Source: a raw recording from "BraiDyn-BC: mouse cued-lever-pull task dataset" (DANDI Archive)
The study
25 mice were imaged over 15 sessions while learning a motor task, to relate cortex-wide activity to movement and to behavioural change. Water-restricted, head-fixed mice pull a lever with the right forelimb within 1 s of a tone and hold it for water.

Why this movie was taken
It samples training day 4 in an awake female VGluT1-Cre::Ai162 mouse (VG1-GC#109, 120 days). GCaMP6s in excitatory neurons reports population calcium through intact skull. Left panel: blue-excited fluorescence, fixed contrast. Right panel: blue minus violet dF/F against each pixel's 25th percentile, -6.3% (black) to +28.8% (white); some blood-flow signal remains on vessels. Olfactory bulbs top, visual cortex bottom, left hemisphere left. 199 frames, 0-59.4 s, each averaging nine raw frames (about 0.3 s), so faster changes are blurred. Scale not recorded. Tones with successful pull: 10.9, 54.9 s (water 11.2, 55.3 s); missed tones: 3.8, 20.3, 30.8, 35.5, 43.0, 47.9 s. Lever pulled around 0.1-0.5, 5.2-7.0, 11.1-16.3, 23.5-27.4, 37.0-39.1, 49.5-51.2, 55.2-58.0 s, with pauses.

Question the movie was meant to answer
Does activity across dorsal cortex change around tones, pulls, licks, water and body movement, and if so where and when?

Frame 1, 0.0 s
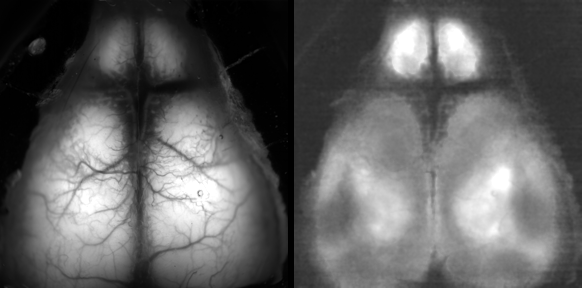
The dorsal cortex of this awake mouse is a set of linked maps: motor areas in front, limb, trunk and whisker somatosensory areas behind and to the side, retrosplenial cortex along the midline and visual cortex at the back, with the olfactory bulbs ahead of them all. Excitatory neurons carry GCaMP6s, which brightens as calcium enters during firing. Each pixel therefore pools many cell bodies and their processes, smoothed by the indicator's slow decay. A right-forelimb pull should engage mainly left motor and forelimb sensory cortex through crossed pathways, although in other mice movement and licking also recruit much of both hemispheres. The experiment asks how tone, pull and reward add to this activity on day 4, when only some tones are answered.

The cortex is already active. Calcium is high in both olfactory bulbs, possibly from sniffing, and in paired medial parietal patches that probably cover limb and trunk somatosensory cortex. The right patch is stronger, with a hot spot at its anterolateral edge, probably forelimb cortex. Frontal motor and posterior visual areas are more moderate, and a lateral patch, probably barrel cortex, is low on both sides. This frame overlaps a brief pull, but the bilateral, right-weighted pattern suggests wider body movement or ongoing sensory input, rather than the right forelimb alone.

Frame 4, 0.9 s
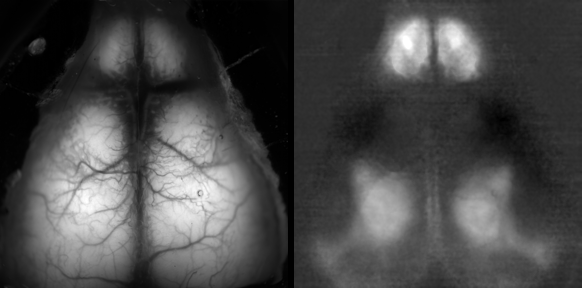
The cortex is falling quiet as the brief pull ends, and different areas are quieting at different rates. Frontal motor and lateral sensory areas drop steeply between 0.3 and 0.6 s. By 0.9 s an anterolateral frontal patch in each hemisphere is below its own baseline. These patches may cover orofacial motor and sensory cortex, but the lick sensor records no contacts here, so the dip does not mark the end of licking; less face or whisker movement is possible. Delayed blood absorption left after violet subtraction could deepen the dip.

The paired limb-trunk patches fade less and now stand out, with a weaker band running posterolaterally along the front of visual cortex. The right forelimb hot spot has sunk below its left counterpart, so the right-sided excess was transient. The remaining signal probably combines ongoing postural or limb input with slow GCaMP6s decay, but indicator decay alone would not explain such regional differences. The olfactory bulbs also decline yet remain the most active. No tone has sounded, so this is not a cue response.

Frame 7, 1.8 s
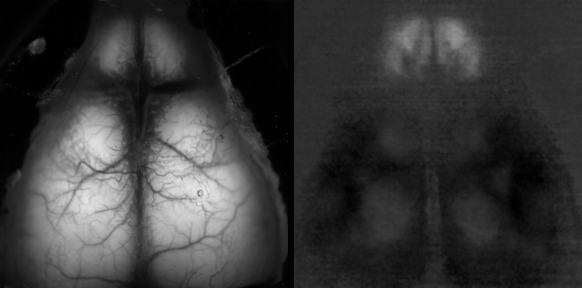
The cortex completes its shutdown: the limb-trunk patches that outlasted the rest have now faded almost to baseline, evenly on both sides. The band in front of visual cortex goes with them, nearly gone by 1.5 s. The parallel, bilateral loss suggests that a shared drive is ending, probably postural or limb input as the mouse settles, though no behaviour is visible. Falling input and GCaMP6s calcium clearance could both shape the steady decline.

The low zone now extends backward from anterolateral frontal cortex into lateral sensory cortex beside the limb areas, and much of the cortex sits below its 25th-percentile baseline. Reduced firing could explain this, but blood-volume increases lagging the earlier activity could add to it. The faint frontal motor spots stand out mainly because their surroundings darken, so they are weak evidence for new activity. The olfactory bulbs also decline but stay above baseline, with patchy remaining activity. There has still been no tone, so this gives a quiet pre-cue state for comparison at 3.8 s.

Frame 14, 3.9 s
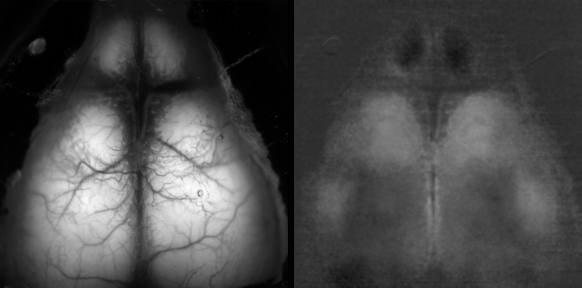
The cortex leaves its trough and enters a different active state, led by frontal motor and whisker sensory areas. Activity bottoms out at 2.1 s. Frontal spots and left-weighted lateral patches, probably barrel cortex, flash at 2.7 s, sink back at 3.0 s and return. By 3.6 s both pairs are strong, with barrel cortex now brighter on the right, while the limb-trunk areas that dominated at 0 s lag behind. The mouse is nearly still on its load sensor (0.2 of the session average) and not licking, so whisking or small facial movements, or arousal, fit better than body movement; none is visible.

The frontal rise precedes the 3.8 s tone, so the tone did not start it. At 3.9 s, just after the tone, frontal activity spreads laterally and the right barrel patch holds, while retrosplenial cortex jumps from about 1 to 5% and limb-trunk cortex leaves baseline. This part was not under way before, so a tone response is a candidate. No pull follows within 1 s.

The olfactory bulbs fall as the cortex rises, their centres dropping below baseline by 3.3 s. Reduced sniff-driven input could explain this, with delayed blood absorption adding to it. Thin midline streaks are probably vascular.

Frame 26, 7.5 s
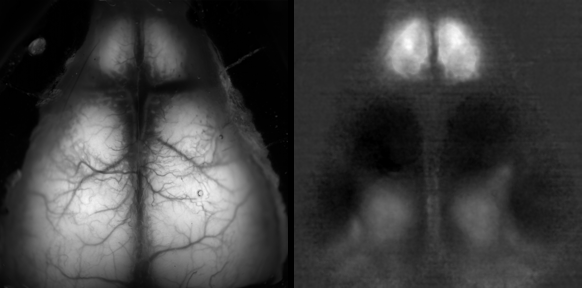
The cortex moves from the whisker-frontal state into a broad movement state, and a pull follows late, 1.4 s after the missed tone. At 4.2 s almost the whole dorsal cortex brightens together, as licking begins at 4.1 s, 0.3 s after the tone; the mouse had therefore responded with its mouth before it pulled. By 4.5 s frontal activity has shifted laterally and the limb-trunk areas have risen. By 5.1 s barrel cortex has dipped while anterolateral cortex, probably orofacial, and the right forelimb hot spot are strong. This build-up starts before the 5.2 s pull and accompanies licking and body movement (load sensor 1.6 times average), so the lever movement did not start it. The hot spot lies on the pulling limb's own side, which also points to wider movement.

Medial frontal cortex fades during the pull, while anterolateral cortex stays strong well after the last lick at 4.8 s, so licking alone does not sustain it. Between 6.9 and 7.5 s, around lever release at 7.0 s, frontal and lateral cortex fall below baseline, but limb-trunk areas persist. This repeats the order seen after the first pull. Delayed blood absorption may deepen the trough.

The olfactory bulbs recover from 4.5 s and peak as the cortex drops, probably with faster sniffing, so they do not simply oppose cortical activity.

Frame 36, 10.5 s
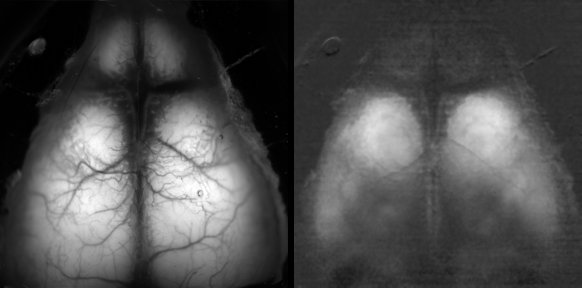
The cortex recovers from the post-pull trough by re-entering the whisker-frontal state, then expands into a strong frontolateral activation before the next tone. First, the limb-trunk areas fade by 8.1-8.4 s, completing the same delayed shutdown as after the first pull. Frontal cortex returns toward baseline while lateral sensorimotor cortex stays low. Medial frontal cortex and right barrel cortex lead the rise from 8.7 s. Both barrel patches are strong by 9.6 s and dip slightly at 9.9 s. The load sensor is at a tenth of the session average from 8 to 10 s and no licks are recorded, so this state belongs to a still body; whisking remains a likely partner.

By 10.5 s frontal activity has surged to about 20% and spread, filling the quiet band between frontal and barrel cortex, while limb-trunk areas rise only modestly. This surge precedes the 10.9 s tone and the 11.1 s pull and licks, so none of them caused it; arousal, anticipation or a facial movement could.

The olfactory bulbs fall mostly before the cortex rises, so their decline probably reflects changing sniff-driven input rather than the cortical activation itself.

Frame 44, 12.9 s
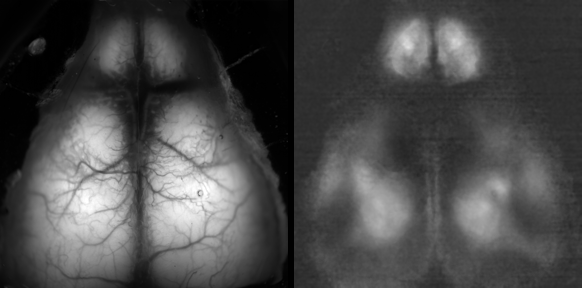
The rewarded trial shifts the cortex from frontal-whisker activation to a limb-trunk and lateral sensory state. Right barrel cortex and limb-trunk cortex are still climbing at 10.8 s, an average that may include the 10.9 s tone; retrosplenial cortex then goes from 1% to 7% by 11.1 s, so a cue contribution is plausible. By 11.4 s, after pull, licking and water, activity has spread back through limb-trunk areas into visual cortex, probably reflecting wider body movement and arousal.

Medial frontal cortex then shuts down first, returning to baseline by 12.6-12.9 s although the pull episode continues, so pulling or holding does not keep it active. Barrel cortex also dims, while limb-trunk areas, forelimb patches and a weaker anterolateral, probably orofacial, strip persist. Licks at 11.1-11.7 and 12.5-12.7 s could contribute to the strip, and body movement (load sensor 1.7 times average from 12 s) to the limb areas. The compact right forelimb spot is brighter until 12.0 s, but by 12.3-12.6 s the left forelimb patch, opposite the pulling limb, is slightly ahead.

The olfactory bulbs switch on by 11.4 s and stay strong, consistent with faster sniffing during movement around reward.

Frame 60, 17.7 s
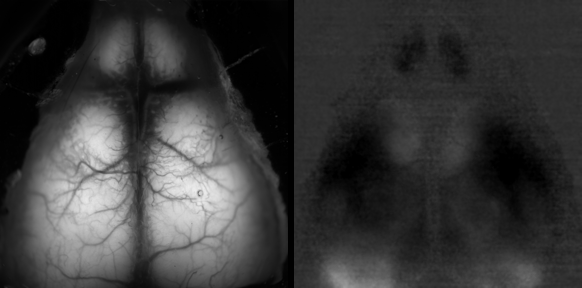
The cortex holds its limb-trunk state through the rest of the pull episode, then shuts it down around release and activates visual cortex. The frontal trough deepens until 14.4 s while the limb-trunk areas stay strong. Their anterolateral, probably forelimb, extensions retract by 16.2 s, leaving rounder cores that may represent hindlimb and trunk. The right hot spot merges into a nearly symmetrical pattern by 13.8 s, so it does not track the pulling limb. Posture or limb input could sustain the cores.

Posterior visual cortex starts rising by 16.2 s, close to release at 16.3 s, and is strong on both sides by 16.8 s. A slight head shift makes edges there, but the response persists at 17.7 s without them, stronger on the left. Eye movement, changed visual input or arousal could drive it.

By 17.7 s limb-trunk activity has collapsed and lateral cortex is far below baseline, perhaps deepened by delayed blood absorption, while weak medial frontal spots remain. The olfactory bulbs peak near 14.4 s, then fall below baseline, probably with reduced sniffing.

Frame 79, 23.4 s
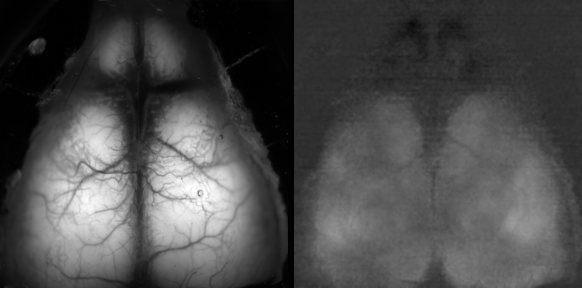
The cortex enters the frontal-whisker state twice, separated by a near-global shutdown, and the second entry gives way to a dorsal-cortex-wide expansion around an uncued pull. By 18.6 s the visual response has gone while frontal motor and barrel cortex are active. The mouse is still (load sensor 0.1 of average) and not licking, which leaves whisking or arousal. Frontal activity is still high around the missed 20.3 s tone, so the miss does not reflect a silent frontal cortex.

Just after the tone, at 20.4 s, retrosplenial cortex steps up by about 5% and posterolateral and limb-trunk cortex by about 4%, while frontal cortex does not. The tone probably reaches cortex, but no lick or pull follows. From 20.7 to 21.6 s almost everything then falls below baseline, deepest in forelimb and limb-trunk cortex. Darkened vessels suggest blood absorption adds to this drop, whose cause is unclear.

Retrosplenial strips and medial frontal cortex recover at 22.2 s and barrel cortex by 22.5 s. By 23.4 s activity fills limb-trunk and visual areas, strongest posterolaterally. This average may include the start of the pull and licking at 23.5 s, but the preceding recovery does not.

The olfactory bulbs return towards baseline during the shutdown, then darken again, probably with changing sniffing.

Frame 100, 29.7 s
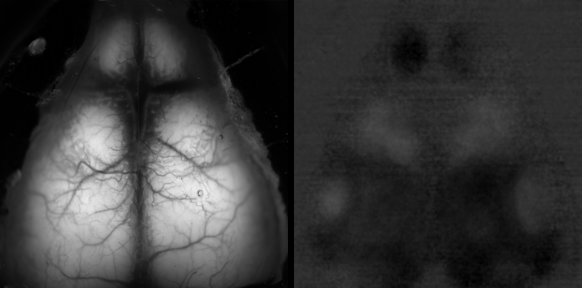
The uncued, unrewarded pull takes the cortex through nearly the same sequence as the rewarded trial, so neither a tone nor water is needed to produce it. Licking starts with the pull at 23.5 s and lasts to 25.0 s although no water comes, and body movement rises to 1.4 times average. By 24.6 s medial frontal cortex has dropped to near baseline while limb-trunk cortex is strongly active on both sides. The forelimb spot is brighter on the right until 24.6 s, then slightly brighter on the left, opposite the pulling limb, at 25.2 s. Right posterior visual cortex also brightens alone, to 15% at 24.6-24.9 s, perhaps from a visual or eye-movement signal. The olfactory bulbs have switched on, weakening the link to reward; sniffing during a movement bout fits better.

Limb-trunk activity persists through the pull and after licking ends, while barrel cortex dims from 25.5 s and the frontal trough deepens by 26.4 s. Sustained postural or limb input could maintain it, with delayed blood absorption deepening the troughs.

Posterior visual cortex rises again from 27.0 s, around release, now mainly on the left, and peaks at 27.9-28.2 s, as after the rewarded pull. Limb-trunk cores then fade, the right faster, and fall below baseline by 29.7 s. Frontal and barrel patches re-emerge weakly as the bulbs darken, probably restarting the whisker-frontal state before the 30.8 s tone.

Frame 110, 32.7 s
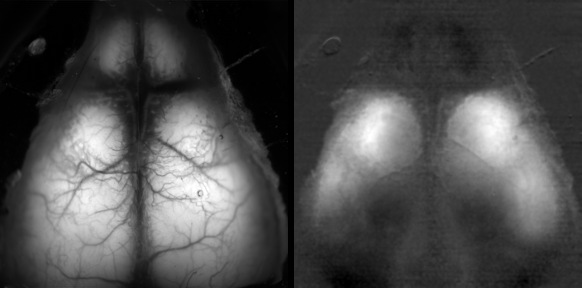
The cortex idles weakly in the frontal-whisker state, responds briefly to the missed 30.8 s tone, shuts down almost everywhere, then rebounds into the strongest frontolateral activation so far, with no pull recorded. At 30.9 s, just after the tone, retrosplenial cortex steps up by about 6% with the front and middle of visual cortex, and by 31.2 s right barrel cortex has risen from 5 to 12%. The response is modest and no lick or pull follows. A similar posterior step came after the 20.3 s tone, again without action, so the tone probably reaches cortex even when the mouse ignores it. By 31.8 s nearly all areas are below baseline except a faint right barrel patch; blood absorption may deepen the drop.

By 32.1 s frontal activity returns more laterally than before, with retrosplenial strips joining. At 32.7 s it reaches about 24%, fills frontal cortex and runs down the lateral strip into barrel cortex, while limb-trunk cores stay low. The load sensor is at a tenth of average and no licks are recorded, so the body is still and the tongue idle; whisking, another facial movement or arousal could drive this. Strong frontal activity therefore requires neither lever pulling nor body movement. The olfactory bulbs stay near or below baseline, so no renewed sniffing burst is evident.

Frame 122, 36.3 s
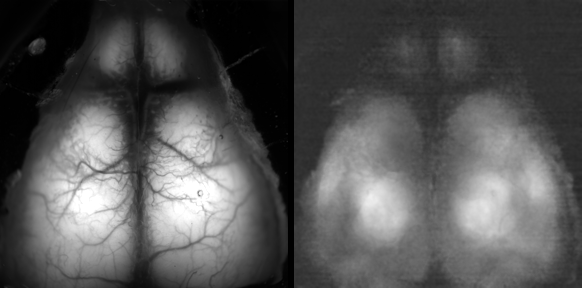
The cortex switches from the frontal-whisker state to the limb-trunk state before the next recorded pull, so lever movement did not start the switch. Frontolateral activity peaks near 33.0 s, drops by 33.9 s, rebounds at 34.2-34.5 s and fades again by 35.1 s. These pulses come without licks and with the load sensor at 0.1 of average, so bouts of whisking or other facial movement, or arousal, are the likelier drivers; limb-trunk cortex stays slightly below baseline.

At 35.7 s, just after the missed 35.5 s tone, a broad right posterolateral patch, probably barrel cortex and neighbouring areas, jumps from 5 to 14%, with a weaker left partner and a small retrosplenial rise. Licking starts at 35.8 s. By 36.3 s both limb-trunk areas have risen to about 22%, visible even in raw fluorescence, with lateral sensory strips and a weak rise in the olfactory bulbs. The tone probably triggered this: a posterior response also followed the earlier missed tones, and after 3.8 s it likewise led to licking and limb-trunk activation, whereas after 20.3 and 30.8 s no lick followed and the cortex fell quiet. The mouse thus appears to hear this tone and act on it with mouth and body. Medial frontal cortex is already low, so its decline does not require a pull.

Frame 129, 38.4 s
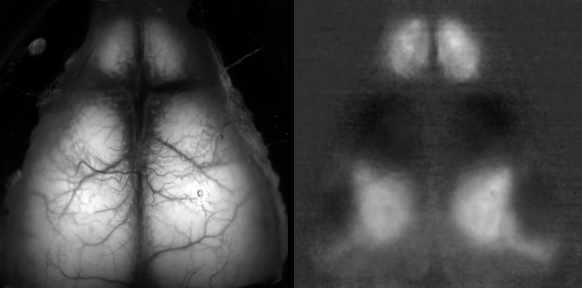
The cortex completes its switch into the limb-trunk state, which peaks as the late pull begins rather than building during it. The pull comes 1.5 s after the missed tone and after a bout of licking from 35.8 to 36.6 s, so it is probably a delayed response to the tone rather than a spontaneous act. Limb-trunk cores and both forelimb patches are already strong at 36.6 s and brightest then or at 36.9 s, an average that may include the 37.0 s pull onset. They then decline slightly, the right forelimb spot lasting longer, but persist while the pull episode continues and body movement stays high (load sensor twice average), so sustained postural or limb input fits better than a lever-locked burst.

Medial frontal cortex quiets first. The lateral sensory strips outlast it until 37.2 s, then fade, leaving barrel cortex near baseline by 37.8 s. Anterolateral frontal cortex keeps sinking to 38.4 s, and this late deepening suits blood absorption lagging the earlier activation, added to reduced firing.

A band along the front of visual cortex emerges on the right by 36.9 s and on both sides by 37.8 s, possibly parietal or higher visual areas receiving movement-related input. The olfactory bulbs climb until about 37.8 s, again without reward, consistent with sniffing during movement.

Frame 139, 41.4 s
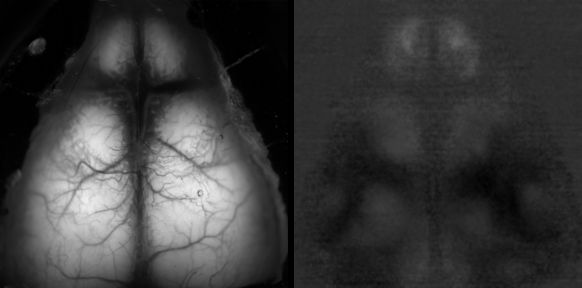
The cortex ends the pull with a brief, near-global burst around lever release, then shuts down. By 39.0 s the frontal trough has lifted and activity runs along the lateral sensory strip, leaving the right barrel core dark. By 39.3 s medial frontal cortex, stronger on the left, lateral strips and posterolateral cortex are all active while limb-trunk cores begin to fade. The rise begins close to the 39.1 s release, so a postural adjustment, whisking or arousal could drive it. Visual cortex joins only as part of this broad wave, unlike its focal activation after the two longer pulls.

Most of the burst is gone by 39.9 s. Compact limb-trunk cores briefly re-brighten at 40.8 s, perhaps from a small trunk or hindlimb movement, then collapse by 41.4 s. Cortex around the former right hot spot falls below baseline, with delayed blood absorption possibly deepening it; faint frontal patches remain. The olfactory bulbs decline more slowly, probably as sniffing subsides.

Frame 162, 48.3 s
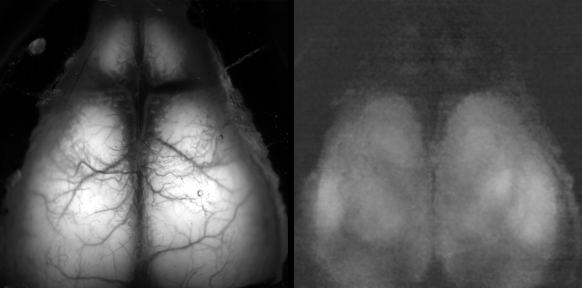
The cortex runs a full activation and shutdown with no recorded pull, then activates almost everywhere around the missed 47.9 s tone. At 42.6 s limb-trunk cortex is deeply quiet. Just after the missed 43.0 s tone, at 43.2 s, almost the whole dorsal cortex steps up by 5-10%, strongest in a right posterolateral patch and clear in retrosplenial and visual cortex, where no rise was under way; the tone probably evokes it. By 43.5-43.8 s the response has narrowed to lateral sensory cortex, stronger on the left and reaching the mirror position of the right hot spot. This probable left forelimb activity could reflect right-limb movement too small to register as a pull. No lick follows.

By 45.0 s frontolateral strips, limb-trunk cores and olfactory bulbs are moderately active, but posterior visual cortex dominates at about 20%. The load sensor stays at 0.2 of average, so large body movement does not explain it. Visual activity outlasts the rest at 45.9 s, so it does not require lever release either; changed visual input, eye movement or arousal remain possible.

By 47.1 s limb-trunk cortex is again far below baseline, perhaps deepened by blood absorption. Barrel and medial frontal cortex jump in the 47.7 s average, which includes the tone, retrosplenial and posterolateral cortex by 48.0 s, and licking begins at 48.2 s. By 48.3 s frontal, limb-trunk and barrel cortex are all active, barrel strongly, while the bulbs stay near baseline. The tone probably drives much of this, though whisking or arousal may have started just before it. The rise precedes the 49.5 s pull.

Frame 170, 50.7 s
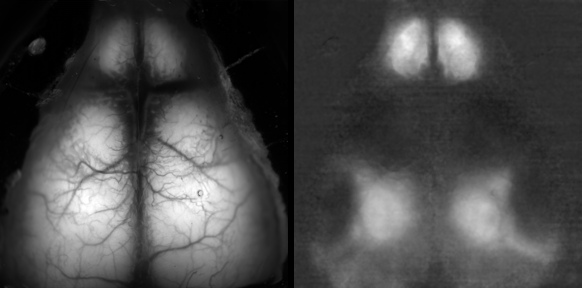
The cortex switches from the barrel-dominated state to the limb-trunk state before the 49.5 s pull, so lever movement again did not start the switch. Limb-trunk cores and the right forelimb hot spot brighten by 48.6 s as the olfactory bulbs turn on, while the mouse licks from 48.2 to 48.8 s; by 49.2 s the cores are strong while medial frontal and barrel cortex have dropped. Licking with postural and body movement would fit. The pull comes 1.6 s after the missed tone. Tone, licking 0.3 s later, limb-trunk activation and a pull at 1.4-1.6 s also followed the 3.8 and 35.5 s tones, so this is probably a late response rather than a spontaneous pull.

Once the pull starts, anterolateral sensory strips, probably orofacial or forelimb, persist on both sides until 49.8 s, then collapse by 50.4 s, as they did within about 0.8 s of the 37.0 s pull. Forelimb activity moves from right-weighted at 48.6 s to left-weighted from 49.5 s, opposite the pulling limb, as crossed control predicts. Anterolateral frontal cortex falls slightly below baseline, probably helped by delayed blood absorption. The cores dim only slightly, and the band in front of visual cortex persists, stronger on the right, suggesting sustained body-related input. The bulbs keep climbing, again without reward.

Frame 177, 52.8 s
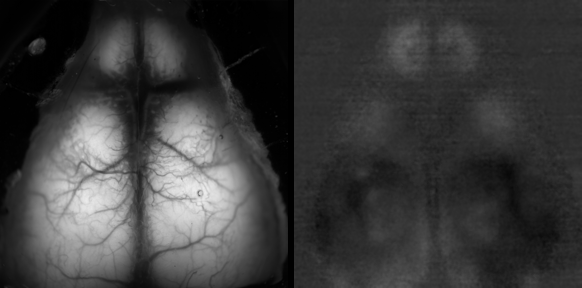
The cortex holds its limb-trunk state past lever release, then shuts it down abruptly. Limb-trunk cores stay strong through the 51.2 s release, and the right one even brightens slightly at 51.6 s, so lever holding alone does not sustain them. Body movement does track them: the load sensor averages twice its usual level up to 52 s and a fifth of it afterwards. Anterolateral sensory strips and the forelimb patch, opposite the pulling limb, are stronger on the left at 51.0-51.3 s, while barrel cortex stays dark.

Between 51.6 and 52.2 s the cores lose about half of their signal and by 52.5 s most of it. Such a drop approaches the speed of GCaMP6s decay, suggesting that firing stopped sharply, although blood absorption may add to it. The olfactory bulbs fall in the same interval, consistent with sniffing and movement ending together. Small posterior visual patches, stronger on the left, appear at 52.2 s, a weak version of the activation seen around earlier releases.

By 52.8 s limb-trunk cores are back at baseline and the forelimb and lateral sensory cortex, including the former right hot spot, is below it. Weak frontal patches re-emerge, brighter on the right, without barrel activity, so this is not yet the full frontal-whisker state.

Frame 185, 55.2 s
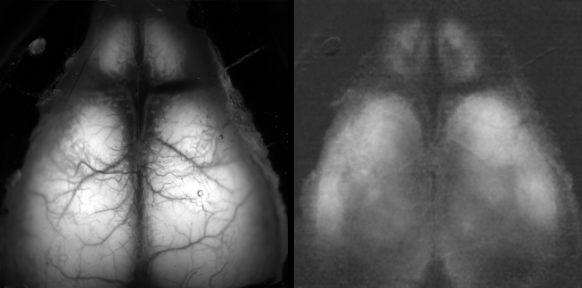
The cortex restarts from a near-global trough in two bursts, and the second, larger one begins with the tone and carries into the rewarded pull. Activity is lowest at 53.1 s, perhaps deepened by blood absorption. By 53.7 s medial frontal and barrel cortex are active on both sides, the frontal-whisker state, but this fades by 54.3 s with no licks and little body movement (load sensor 0.2 of average), consistent with a short bout of whisking or arousal.

At 54.6 s frontal, barrel and limb-trunk cortex are all near or below baseline. In the next average, which begins at about the 54.9 s tone, anterolateral frontal cortex leaps from 2 to 14% with the lateral sensory strip. Because no rise is visible before it, the tone, or a response prepared on hearing it, is the likeliest trigger. At 55.2 s the surge is stronger, barrel cortex most clearly, and reaches limb-trunk and retrosplenial areas modestly; pull and licking begin in this average and could add to it. Activity is bilateral rather than concentrated opposite the pulling limb.

Both successful trials thus pass through frontolateral activation, but at 10.5 s it preceded the tone and here it follows, and similar states also occurred with no tone or pull. The olfactory bulbs peak near 54.0 s and remain moderately active, so their rise precedes reward.

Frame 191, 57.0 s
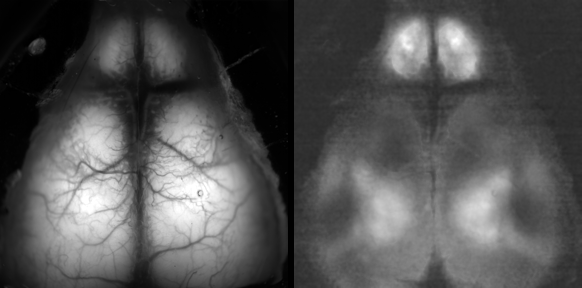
The second rewarded trial moves the cortex from frontal-whisker to limb-trunk activity, and here the switch follows pull and water instead of preceding the pull as at 37.0 and 49.5 s. What stays constant is licking: it starts at 55.2 s with the pull and the limb-trunk areas rise within about 0.3-0.6 s, much as they rose with licking before those late pulls. The unrewarded 23.5 s pull, also with licks, showed the same order, so reward is not required.

Medial frontal cortex already fades at 55.5 s, while lateral frontal and sensory strips stay active and limb-trunk areas begin to rise. The right forelimb hot spot peaks at 55.8 s, ahead of the bilateral cores at about 56.1 s, then fades until the two sides nearly match. This transient on the pulling limb's own side could reflect left-forelimb or postural adjustment. Barrel cortex dims from 56.1 s, but a strip in front of it, probably orofacial, persists past the last lick at 56.4 s, so licking can explain only part of it. The band in front of visual cortex appears right first, then on both sides.

The olfactory bulbs are still climbing at 57.0 s as body movement rises (load sensor 1.4 times average), consistent with sniffing. Delayed blood absorption may deepen the medial frontal dimming.

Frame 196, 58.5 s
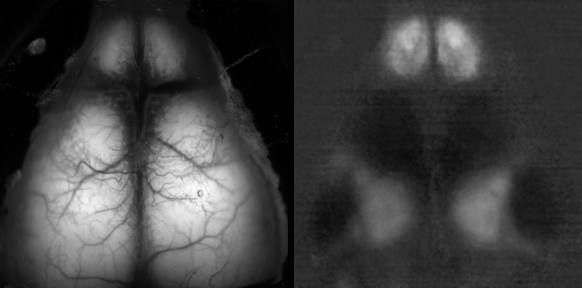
The cortex holds its limb-trunk state to lever release at 58.0 s, then that state itself loses half its strength. The cores dim only gradually until 58.2 s, then fall from about 15% to 7-10% by 58.5 s, together with the forelimb patches, lateral sensory strips, retrosplenial cortex and olfactory bulbs. This is the steepest loss anywhere; frontal, barrel and visual cortex, already near baseline, slip only slightly, frontal and barrel cortex going below it. The cores therefore still stand out, the right slightly brighter. Such a shared drop just after release suggests that limb and postural input is easing, with slow GCaMP6s decay carrying the rest. Delayed blood absorption may deepen the frontal and barrel troughs.

A left anterolateral sensory strip, probably forelimb or orofacial, brightens by 57.6-57.9 s, exceeding its right partner, then fades. A left-weighted strip also appeared around the 51.2 s release, and the last lick was at 56.4 s, so right-forelimb input near release fits better than licking. Visual cortex falls instead of activating, so its response does not reliably follow release this quickly.

The olfactory bulbs stay strong until about 58.2 s, then decline, probably as sniffing eases.

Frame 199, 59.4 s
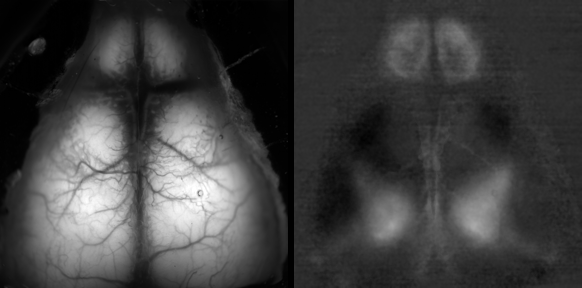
The cortex starts to shut down after the second rewarded pull, but limb-trunk cortex then reactivates. The cores reach their low of about 4% at 58.8 s, edge up at 59.1 s and brighten sharply on both sides to about 10% by 59.4 s, strongest posteriorly and with the right forelimb extension returning. Slow indicator decay cannot produce this rise, so firing probably resumed. The load sensor stays above average over these last 2 s (1.3), so a trunk or hindlimb movement could drive it, as suggested for the smaller rebound at 40.8 s; the lever was released at 58.0 s and no licks are recorded, so neither pulling nor licking explains it. Streaks along midline vessels and a right-hemisphere vessel appear at the same time, probably from blood flow or slight movement, and are weak evidence for retrosplenial firing.

Medial frontal cortex returns near baseline by 59.1 s, while anterolateral frontal cortex reaches its trough then and partly recovers. Delayed blood absorption may contribute to that trough. The olfactory bulbs keep fading, their centres faster than their rims, so this rebound comes without the bulb activation seen in earlier limb-trunk bouts, probably because sniffing is easing.

